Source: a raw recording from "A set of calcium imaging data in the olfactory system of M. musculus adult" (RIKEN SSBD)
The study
In vivo two-photon GCaMP imaging of sensory neuron cell bodies, their axon terminals in glomeruli, and mitral/tufted cells, comparing activity during nasal airflow and during odors at several dilutions.

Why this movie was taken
It is one recording of a collection; narrow strips were scanned fast (about 28 Hz) to follow single sniff cycles. A living, tracheotomized mouse expresses GCaMP3 (brighter when calcium rises) in mitral/tufted cells, inferred to be dendrites in glomeruli. Artificial sniffing runs at one cycle per 0.6 s (inferred). Butyric acid 1:100 (inferred from the label) is given for 12 s; onset near 55 s is inferred, not recorded, so it would end near 67 s. Both panels show the same 449 x 24 µm strip, 0.66 µm per pixel. Top: fluorescence, lightly smoothed. Bottom: dF/F against the 48-53 s mean, blurred 4 µm: black no change, red +30%, yellow +80%, white +150% or more, blue -25%, cyan -50%. The 273 frames, each a mean of 3 scans, are 0.102 s apart and cover 48.0-75.8 s of 81 s. No motion or bleaching correction.

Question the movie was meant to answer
Does the calcium signal in the strip change around the odor period, and if so where, when and in which direction, and does it follow the sniff cycle?

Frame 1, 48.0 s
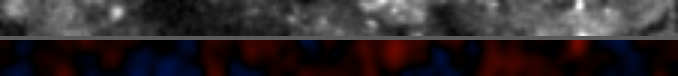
The strip probably crosses the apical dendritic tufts of mitral and tufted cells, the olfactory bulb's output neurons, where they branch inside glomeruli. Each glomerulus gathers axons from sensory neurons that share one odorant receptor. Those axons release glutamate onto the tufts, and depolarization lets calcium in through glutamate receptors and voltage-gated channels, which brightens GCaMP3. Juxtaglomerular interneurons, and granule cells deeper in the bulb, inhibit the same output cells, so calcium can fall as well as rise. In other work, airflow alone also drives many sensory neurons through mechanical sensitivity, giving mitral and tufted cells a sniff-locked rhythm before any odor arrives. Here the artificial sniffs continue while butyric acid is added, which tests whether odor excites, suppresses or retimes that rhythm in each glomerulus.

The tissue is now in its pre-odor state, with air only. Resting GCaMP3 is uneven: brighter patches of neuropil, probably dendritic tufts, are separated by a dim stretch, and a few compact bright spots may be thick dendrites or small tufted cell bodies. Calcium departs only weakly from baseline, with small rises and falls intermingled and no strong glomerulus-wide response. Some of this patchiness is probably photon noise, and one frame cannot show whether calcium follows the sniff.

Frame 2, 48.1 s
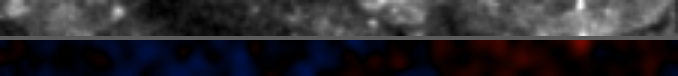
The output-cell dendrites remain in their air-only state, with only weak calcium departures. In the best-labelled patch of neuropil, fluorescence falls from about +8% to baseline within 0.1 s. GCaMP3 releases calcium with a half-time near 0.13 s at 37 °C in vitro [PMC4630588], so a drop this fast is possible if calcium entry stopped as one sniff's glutamate input ended, although photon noise and slight tissue movement could add to it.

Two features are less random. The compact bright spot, possibly a thick dendrite or small cell body, stays above its baseline in both frames, which could reflect spontaneous firing or a small shift of a sharp structure in the focal plane. The weak departures also now sort by region: the dim stretch and the tissue around it lie mostly slightly below baseline, while the neuropil around the bright spot lies slightly above. Glomeruli at different sniff phases could produce this, but one-sixth of a cycle cannot show a rhythm.

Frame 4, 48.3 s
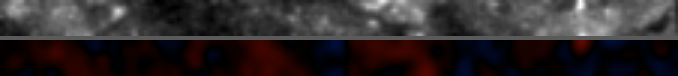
Calcium may be rising weakly in the output-cell dendrites over much of the strip, in step with an air-driven sniff. The best-labelled patch changes most, from about baseline to +7% within 0.2 s, and the edge of the dim stretch rises by a similar amount. The dim stretch itself goes from slightly below baseline, through a mixed state, to slightly above, while the neuropil around the persistent bright spot slips back toward baseline. GCaMP3 can brighten this fast, and the rise builds over successive frames across tissue that stays in place, so a weak burst of glutamate input is plausible.

The slip around the bright spot is only about 1 to 3%, so it could be slow drift rather than glomeruli at a different sniff phase. The sequence covers only a third of a cycle and must recur every 0.6 s to count as rhythm. Noise remains an alternative, especially in the dim stretch, where few photons are collected. The regional split noted at 48.1 s was therefore momentary, not a stable difference between regions; only the bright spot stays above baseline.

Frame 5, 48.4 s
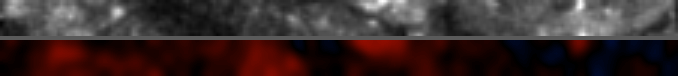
Calcium is now climbing together in output-cell dendrites over more than half of the strip, which fits a shared volley of glutamate input from one air-driven sniff. The neuropil that began rising by 48.3 s strengthens in place. In the bright tuft patch at one end, dF/F roughly doubles, from about +6% to about +14%. Similar foci, each tens of micrometres wide, grow at the edge of the dim stretch and in the next bright patch. Because well-labelled tufts take part, photon noise now explains this less well than I suggested at 48.3 s.

The neuropil around the persistent bright spot stays near or slightly below baseline, so its glomeruli may be weakly driven, inhibited or at another sniff phase. Slight axial movement, for example from the animal's own breathing through the tracheal tube, could also brighten tissue broadly. A fall and a repeat near 0.6 s are still needed to establish a sniff rhythm.

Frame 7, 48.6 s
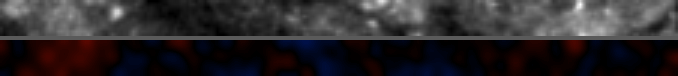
The air-driven calcium rise is now ending in most of the output-cell dendrites, as expected if glutamate input pauses between sniffs. The focus at the edge of the dim stretch weakens first. The one in the next bright patch holds on, then drops to about baseline within the last 0.1 s. The dim stretch ends close to baseline, near where it was at 48.0 s, so rise and fall together span roughly one 0.6 s cycle. Because baseline averages many cycles, this return could be an ordinary trough rather than active inhibition.

The tufts at the near end stay weakly elevated, which suits lingering calcium or slow GCaMP3 unbinding. The abrupt loss in the bright patch, from about +10% to zero in 0.1 s, is at the fast limit for an indicator with a 0.13 s half-time, so it needs an abrupt end of calcium entry, and movement or noise may add to it. Around the persistent bright spot, the neuropil changes by no more than about 1%, so it shows no sniff response in this cycle. One cycle is not yet a rhythm; the next must repeat it.

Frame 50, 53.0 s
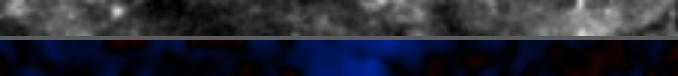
The output-cell dendrites now show a repeated air-driven rhythm, strongest in the best-labelled bright patch. There calcium has peaked about every 0.6 s since 48.4 s, typically swinging from about −8% to +7%. The dim stretch and its edge follow more weakly: calcium goes from a trough at 52.4 s to a peak near 52.6 s, then falls below baseline again by 53.0 s. Peaks in the two regions fall within about 0.1 s of each other, so one volley of glutamate per sniff probably reaches several glomeruli. Brain movement could share this period, but the strip slides sideways by only about 0.2 µm, too little for this swing, and the far-end neuropil scarcely cycles.

The tufts between the dim stretch and the bright patch sink to about −5 to −10% by 52.4-53.0 s, staying low even while their neighbours peak. Slow loss of spontaneous drive or local inhibition could explain this, as could focal drift; bleaching alone should be less patchy. Odor is not yet due, so this cannot be called odor suppression. Neuropil around the compact bright spot barely cycles, and the spot no longer stays above baseline, so its early elevation was temporary.

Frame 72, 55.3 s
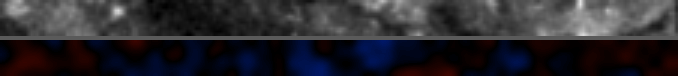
The output-cell dendrites keep taking air-driven volleys, with no clear butyric acid response yet. The bright patch continues to peak about every 0.6 s, near 53.2, 53.8, 54.3 and 55.0 s. In the last full cycle its calcium lies at about −13% at 54.7 s, reaches about +4% by 54.9-55.0 s and is back below baseline by 55.3 s. This regularity makes sniff locking likely in this patch, although sniff timing itself is not recorded.

The tufts between the dim stretch and the bright patch stay slightly below baseline through this last cycle, apart from their margin beside the patch. The dim stretch peaked with the patch near 53.2 and 54.4 s but hardly rises around 55.0 s, so the weaker glomeruli probably respond unequally from sniff to sniff, or their signal there is near the noise.

The tufts at the near end are slightly raised at 55.3 s, but no more than in earlier cycles. Odor may be only just arriving, since onset is inferred, and receptor transduction plus GCaMP3 add delay.

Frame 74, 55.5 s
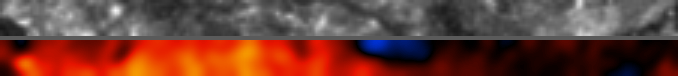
The output-cell dendrites now respond strongly, probably to the first sniff carrying butyric acid. Sensory neurons tuned to it would release far more glutamate than air alone evokes, depolarizing the tufts and letting calcium in. Calcium starts near baseline at 55.3 s, reaches roughly +15 to +30% at 55.4 s, and exceeds +50% in places by 55.5 s, well above earlier sniff peaks. The rise spans about 240 µm, from the near end through the dim stretch into the neighbouring tufts, so it probably involves several glomeruli. The dim stretch therefore holds responsive dendrites, where faint branches now brighten. The far end barely changes.

The bright patch bordering the active zone does the opposite. Its calcium falls to about −12% on average and −20% in places, just when its next air-driven rise should be starting. The tissue has shifted by well under 1 µm, too little to explain this loss, so odor suppression is likely, although an axial shift is not excluded. Lateral inhibition could cause it, but so could weaker sensory input: in other work, suppressed calcium in these cells nearly always came with suppressed glutamate [PMC8059884]. The excitation falls on the next expected sniff, but one cycle cannot show odor locking.

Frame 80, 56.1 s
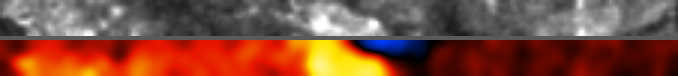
The output-cell dendrites now probably receive a second odor-laden sniff, and one tuft group answers it far more strongly than its neighbours. The first response peaks broadly at 55.6-55.7 s, then weakens through 55.9-56.0 s, most clearly in the dim stretch, as expected if glutamate input pauses and calcium is cleared. It stays well above baseline because clearance and GCaMP3 dimming are incomplete between sniffs.

By 56.1 s, the tufts between the dim stretch and the bright patch, now the core of the response, jump from roughly +50% to near +100% within 0.1 s. Their bright foci keep their positions, favouring calcium entry over movement. This comes about 0.6 s after the first surge, supporting sniff locking. The dim stretch, which led the first surge, has only begun to rebound, so it may be later, adapting or inhibited.

The far-end tufts gain a weak rise from about 55.5 s, reaching about +12% by 55.7 s, probably modest odor input or scattered out-of-focus light. The bright patch beyond the core skips the air-driven peak due near 55.6 s and stays flat at about −13 to −16%. Its air rhythm has therefore stopped along with its drop in calcium, which fits sustained inhibition or loss of sensory input better than a tissue shift, since a shift alone would leave the cycling in place.

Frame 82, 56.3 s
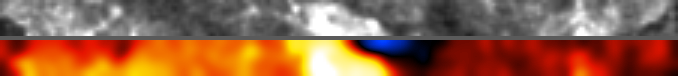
The second odor-driven calcium rise now spreads through most of the responsive output-cell dendrites. The core tufts climb from near +100% to about +150% at their strongest by 56.2 s, then level off, probably as glutamate input wanes; the top of the dF/F scale could hide a further rise. The dim stretch rebounds from roughly +40% to +60% about 0.1 s behind the core, so it was late on this sniff rather than shut down by adaptation or inhibition. Its recovery about 0.6 s after the first surge strengthens the case for sniff locking.

At the far end, a compact bright structure and its adjoining branches reach about +40% by 56.3 s, while the surrounding neuropil rises less. This local, delayed rise argues against scattered light alone and suggests weaker input to another glomerulus, although the structure's upper part lags, so a slight shift may contribute. The bright patch beside the core stays near −15% and misses another air-driven peak, due about now. Its suppression holds through the sniff, neither deepening nor releasing, although the core's calcium is at its highest.

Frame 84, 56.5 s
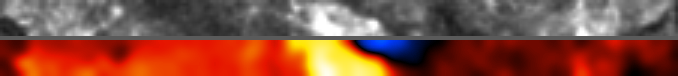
The odor-driven calcium rise now subsides across the responsive output-cell dendrites, probably as glutamate input pauses between sniffs. Calcium in the near-end tufts and dim stretch falls steadily from about +50 to +60% to about +35 to +40%, while the core declines only modestly from about +150% at its strongest. The foci keep their places, so a large sideways shift is unlikely. The fall comes about 0.6 s after the first response began to weaken, giving a second rise and fall at the sniff period.

The core may hold calcium longer because its better-tuned sensory axons keep releasing glutamate, or because GCaMP3 dims slowly from a high load. The far-end tufts also weaken, although the compact structure stays above its surroundings, consistent with a small response there.

The bright patch beside the core remains suppressed at about −15 to −17% and scarcely changes while excitation fades. Its calcium follows neither the neighbours' rise nor their fall, so sustained inhibition or a lasting loss of its own sensory input fits better than a sniff-locked dip.

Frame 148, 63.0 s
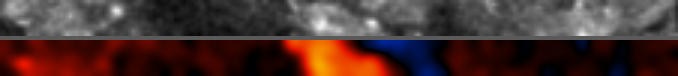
The output-cell dendrites have lost much of their odor response although butyric acid should still be flowing, probably because their drive has adapted. The dim stretch falls from about +40% to +15% by 58 s and about +5% by 63.0 s, and the far-end tufts return almost to baseline. The core stays responsive but weaker, its strongest part down from about +150% to at most about +80%. Sensory neuron adaptation fits, since habituation of glomerular responses to a 30 s odor was traced mainly to the periphery in other work [PMC4585128]. Presynaptic inhibition or a falling odor concentration could add to it; bleaching should be less selective.

The core cycles throughout, with a trough near 62.6 s, a steep rise to 62.8-62.9 s and a decline by 63.0 s. This peak comes about eleven 0.6 s cycles after the one near 56.2 s, so sniff timing survives as the response shrinks. Near-end tufts cycle too, about 0.1 s ahead of the core.

The bright patch beside the core stays below baseline and nearly flat until about 59.9 s, then begins to cycle again with roughly half its air-only swing. Scattered light from the core cannot explain this alone, because the core cycled just as strongly before. Its suppression is probably easing, although slow sideways drift contributes to the low fluorescence of the band beyond it.

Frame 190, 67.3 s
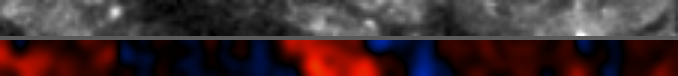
The output-cell dendrites of the core have settled into a sustained, sniff-locked odor response, no longer adapting much. Over this cycle, calcium in its strongest part rises from about +40% at 66.8 s to roughly +70% at 67.1 s. That peak is nearly as high as the one at 62.8-62.9 s and falls about seven 0.6 s cycles later. Calcium now drops further between sniffs than at 56.3-56.5 s, probably because smaller glutamate volleys leave less calcium to clear. The fall by 67.3 s roughly halves the signal in 0.2 s, which GCaMP3's half-time of about 0.13 s at 37 °C in vitro [PMC4630588] allows without movement. A brief tissue jerk of several micrometres near 65.4 s passed within 0.3 s and does not set this rhythm.

Near-end tufts cycle clearly, to about +40% at their focus. The dim stretch hovers around baseline, much as before odor, so adaptation or inhibition probably differs between glomeruli.

The bright patch beside the core stays below baseline but cycles at about half its air-only swing, its calcium rising as or just after the core peaks. Partly restored sniff input fits that better than inhibition deepening with each sniff, though spillover from the core may add to it. Odor offset is due, but its effect is not yet distinguishable from an ordinary trough.

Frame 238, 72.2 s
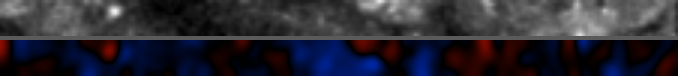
The output-cell dendrites have exchanged roles since odor ended: the excited core falls silent and the suppressed bright patch rebounds. From 67.4 s, core calcium falls to baseline within about 0.3 s and below it by 67.9 s. Over the same moments the bright patch climbs from about −6% to +29% at 67.7 s and +41% at 68.2 s, far above its air-only peaks, then subsides while cycling every 0.6 s. Release from inhibition, returning sensory input or postinhibitory rebound firing could each produce this. By 71.7-71.8 s its peaks are down to about +16%, with a trough at 72.1 s and a new rise at 72.2 s. Near-end tufts and the dim stretch sink weakly with that trough.

The core stays near −10 to −15% through whole cycles, below nearly all its air-only values, and its own air rhythm has almost vanished. Spent sensory-neuron drive, lingering inhibition or an afterhyperpolarization could explain it. Bleaching fits poorly, since near-end tufts lie at baseline.

The strip has slid about 1.6 µm along its length since the start. That explains the paired rises and falls around sharp far-end structures and much of the low fluorescence in the dim stretch and in the band beyond the bright patch, but it would leave the core almost unchanged. A shift in depth is not excluded.

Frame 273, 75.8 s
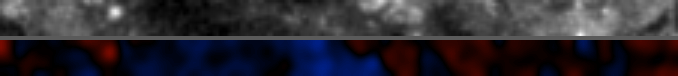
The output-cell dendrites of the bright patch are back in their air-driven rhythm, but the former odor-responsive core has not regained its baseline about 9 s after the inferred offset. Since 72.2 s the patch has kept peaking about every 0.6 s with much the same swing as before odor, around a level still a little raised as its rebound fades. In the last cycle its calcium rises from near baseline at 75.2 s to about +15% on average at 75.4 s, returns to baseline by 75.6-75.7 s and begins climbing again at 75.8 s. Near-end tufts and the dim stretch move weakly with it. A brief tissue jolt near 74.9 s probably enlarges the peak there.

The core stays near −10 to −15% and hardly cycles, its depressed area narrowing slightly as its neighbour peaks. Lasting adaptation or inhibition could lower its resting drive; sideways drift does not account for it, though a shift in depth remains possible. Bleaching alone fits poorly because near-end tufts lie at baseline. The decrease in the band beyond the bright patch has largely retreated and now cycles around baseline as the strip slides partly back, so drift probably caused much of it.

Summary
Sensory axons release glutamate onto mitral and tufted cell dendrites in glomeruli, and the calcium that enters brightens GCaMP3. From 48.0 to 55.3 s, air alone drives a weak calcium rhythm every 0.6 s. It is strongest in one well-labelled bright patch, smaller in the dim stretch and near-end tufts, and close to absent at the far end. Between 55.3 and 55.5 s, calcium surges across about 240 µm, probably on the first sniff carrying butyric acid. A second surge peaks near 56.2-56.3 s, reaching about +150% in a core tuft group. At the same onset the bright patch beside the core drops to about −15% and loses its rhythm.

The responses then diverge. The dim stretch is near baseline by 63.0 s, the core still cycles to about +70 to +80%, and the near-end tufts keep a smaller plateau. The bright patch stays low, regaining about half its swing from about 60 s. From 67.4 s the core falls below baseline while the bright patch rebounds to about +41% at 68.2 s, cycling with each sniff. A faint near-end elevation lasts until about 69 s. By 72.2-75.8 s the patch is close to its air-only rhythm, while the core stays low with little rhythm.

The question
The movie answers this largely. Calcium clearly changes around the odor period, in both directions. It rises from about 55.4 to 67.4 s, strongest in the core and weakest at the far end. It falls in the bright patch over the same 12 s and overshoots afterwards. That duration matches the odor, although its timing is inferred. The same suppression and rebound recur in three other trials of this field, with the suppression weaker in one, so a chance tissue shift is unlikely.

The signal follows the inferred 0.6 s cycle before, during and after odor. The cycle peaks in air at nearly the same time as in the near-end odor response, and about 0.06 s earlier than in the core. Sideways movement is too small to produce the bright patch's air rhythm, and the far end does not share it, but without an airflow trace true sniff phase cannot be stated, and movement in depth is not excluded.

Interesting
1. Odor silences the glomerulus that air drives best and releases it with a rebound. Suppression in this trial is fairly certain; its cause is not. Lateral inhibition is possible, but in other work suppressed calcium in these cells nearly always came with suppressed glutamate [PMC8059884]. Imaging glutamate and calcium together in this patch, then silencing inhibitory interneurons, would separate these.

2. The dim stretch loses its response by 63.0 s while near-end tufts sustain theirs. Their sensory neurons may adapt differently, or local inhibition may differ. The difference is fairly certain in this trial; its cause is not. Imaging the axon terminals and dendrites of the same glomeruli, with and without GABA-B blockade, would help.

3. The most strongly excited core stays at −10 to −15% about 9 s after offset and its air rhythm nearly disappears. Depressed sensory drive, lingering inhibition or afterhyperpolarization could cause this. The dip recurs in the other three trials and sideways drift does not explain it. Blank trials, varied concentration and a calcium-insensitive red marker would test whether it is physiological.

